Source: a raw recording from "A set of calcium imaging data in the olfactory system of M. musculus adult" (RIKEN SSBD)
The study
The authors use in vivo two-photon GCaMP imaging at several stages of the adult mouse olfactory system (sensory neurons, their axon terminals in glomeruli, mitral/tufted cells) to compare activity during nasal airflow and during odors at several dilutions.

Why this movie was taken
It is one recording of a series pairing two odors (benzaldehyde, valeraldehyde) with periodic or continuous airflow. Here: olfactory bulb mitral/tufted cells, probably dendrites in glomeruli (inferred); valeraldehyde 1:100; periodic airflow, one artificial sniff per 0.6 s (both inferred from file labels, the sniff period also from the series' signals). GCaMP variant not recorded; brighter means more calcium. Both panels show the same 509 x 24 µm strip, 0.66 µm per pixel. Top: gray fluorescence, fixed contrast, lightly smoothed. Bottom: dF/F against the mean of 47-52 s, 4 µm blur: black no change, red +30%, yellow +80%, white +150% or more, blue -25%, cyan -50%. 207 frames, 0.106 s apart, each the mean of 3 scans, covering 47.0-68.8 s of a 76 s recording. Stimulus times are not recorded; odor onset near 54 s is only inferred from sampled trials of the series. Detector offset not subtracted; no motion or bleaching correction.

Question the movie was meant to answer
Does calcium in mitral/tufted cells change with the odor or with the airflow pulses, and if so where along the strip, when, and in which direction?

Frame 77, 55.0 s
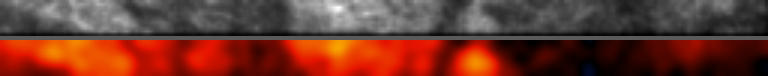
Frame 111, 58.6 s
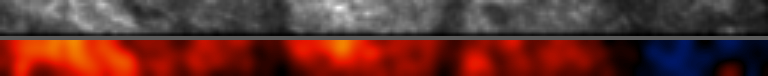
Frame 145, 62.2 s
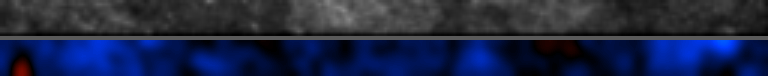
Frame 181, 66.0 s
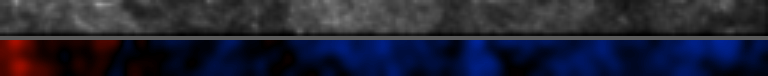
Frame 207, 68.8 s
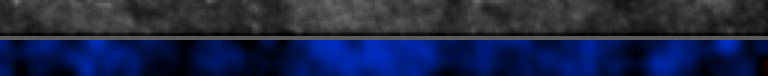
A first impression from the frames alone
A local after-response outlasts the odor by about 6 s and holds between airflow pulses. Seen: as the far-end tufts fall to or below their means (60.7-62.2 s), a compact spot at their outer edge stays raised. It is still raised at 62.2 s, an airflow trough when nearly all the strip is below its mean. It strengthens and widens near 62.6-64.4 s, remains raised at the 66.0 s trough, and fades by about 67.5 s. The notes mention the spot only as perhaps one cell and do not follow its growth or tonic course. Inference: persistent firing or a calcium plateau in one cell or a small dendrite group, for example an external tufted or juxtaglomerular cell, or delayed rebound in an adjacent glomerulus cut by the strip edge. Alternative: slow tissue or focus drift brings a bright structure into the plane; small bright points near this edge are clearer in the raw fluorescence after odor.

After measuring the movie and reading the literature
One cell-sized spot stays active after odor
In the mouse olfactory bulb, one spot about the size of a small cell kept raised calcium for several seconds after an odor ended while its surroundings fell within about a second, with a half-time near 5 seconds in 2 of 2 valeraldehyde trials and near 2 seconds in 4 of 4 benzaldehyde trials at the matched place.

A mitral/tufted glomerulus driven by sniffed odor normally pulses with each sniff and goes quiet when the odor stops. The far-end tuft here does that. Beside it, a spot about 9-11 µm wide stays up for several seconds: half-time 4.6 s, and 5.2 s in the repeat, so 2 of 2 valeraldehyde trials.

What could not be tested comes first: cell type, spiking, axial motion, and whether odor rather than session sets the tail.

The spot is real. It is the strongest persistent blob of the strip in both trials, and no choice of background subtraction removes its tail. The in-plane shift after odor is half a pixel and stays constant while the spot fades.

Three parts of the description change. The activity does not begin after the odor: once the surround is removed it is absent in the first sniff, builds during the odor, and persists. It does not strengthen later. The 'spread' is mostly a separate upper-edge structure that dips below baseline at odor-off and then recovers past it in sniff-locked steps. The ripple on the spot matches the surround's in size; after removing it none is left in one valeraldehyde trial, while a small residual above noise is left in the other.

A post-odor spot lies near the registration-predicted place in 5 of 5 other movies, but it is weak in one continuous-flow trial (rank 6 of 86), and both continuous-flow fields move. The decay time constant is 1.4-1.7 s in 4 of 4 benzaldehyde trials against 5.2-5.5 s in 2 of 2 valeraldehyde trials. If this is one cell, a fixed indicator decay cannot explain both. The match is probable, not proven: the benzaldehyde field is shifted, aligns moderately (r 0.27-0.54) and may differ in depth. Brightness was probably scaled per movie, so response sizes cannot be ranked across odors.

Could processing create this? Averaging three scans and smoothing cannot make a local tail of seconds. The dF/F display exaggerates it over a dark patch, but it is also first in absolute units. The excerpt ends before a full return is certain.

A slow response resembles glomerular interneurons or slow mitral cells more than fast on/off tufted cells (PMC4219419), whereas the labelling was aimed at mitral/tufted cells; the class stays open. Cells that outlast stimulation by seconds beside fast neuropil are known (PMC6175855). What is left as new is the odor difference at one spot. The source paper was not readable.

A decisive test would interleave both odors in one plane with a calcium-insensitive label and a wider field.

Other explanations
1. Drift or focus: about 3%. Against: shift at most 0.55 px and constant from 63 to 68 s while the spot fades; appears in the repeat; builds during odor. Small axial motion is not measured directly. Both continuous-flow movies do move 2-5 px, so those two trials are weak evidence.
2. Slow indicator or buffering in one soma with no continued drive: about 25%. For: soma-sized; near-exponential 1.4-1.7 s decay with benzaldehyde. Against: 5 s and a shoulder with valeraldehyde. Depends on the cross-session match; response size cannot be compared.
3. Lingering odor or input from a glomerulus outside the strip: about 25%, and compatible with the main reading. For: middle zones of the strip are still +0.04 at 1-2.2 s after valeraldehyde. Against: all zones of the main movie are at or below baseline by 3-4.2 s, when the spot is still high; little sniff-locking of its own signal.
4. Delayed rebound: about 3% for the spot (no dip). Likely for the top-edge structure, which dips then overshoots.
5. dF/F display inflation over a dark patch: rejected as sole cause; it is rank 1 in absolute units, though the colour map exaggerates it against bright tufts.

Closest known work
Nearest: PMC6175855 (opened, passages). Glomerular-layer interneuron signals climb through optogenetic single-glomerulus stimulation and often outlast it by several seconds while neuropil follows the stimulus; a few mitral cells do so. Same: slow outlasting cell beside fast neuropil. Left as new: only the difference in tail length between two odors at one matched spot (2 against 4 trials).
PMC4219419 (opened, passages): mitral cells and glomerular interneurons can rise and decay slowly; tufted cells are fast on/off, with no off-responses in almost 1000 external tufted cell-odor pairs. Argues against a typical external tufted cell.
PMC3578271 (opened, passages): juxtaglomerular OFF cells (3%) starting at odor offset; ours starts during odor.
PMC6597857 (opened, passages): somata of one glomerulus differ in dynamics; mitral responses can outlast sensory input. It cites Carlson 2000 on long-lasting mitral depolarizations (PMC6772924: tried, not open).
PMC8275716 (opened, no matching passage).
PMC4294165, PMC5719977 (search abstracts only): sustained afterdepolarizations in accessory-bulb mitral cells; mitral adaptation to background odors.

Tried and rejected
Drift: rejected for the valeraldehyde movies. Saturation: absent. Spot growth: rejected, a second structure accounts for the spread. Jump at odor-off under unscaled subtraction: shrinks when scaled, so no off-response claimed. ROI picked after the fact: registration-predicted ROIs give the same half-times. Subtraction artefact: unsubtracted half-times are 5.3-5.4 s against 1.9-2.3 s. Withdrawn from my first draft: that benzaldehyde gives a larger response, because per-movie scaling is likely. Valeraldehyde with continuous flow was not available.

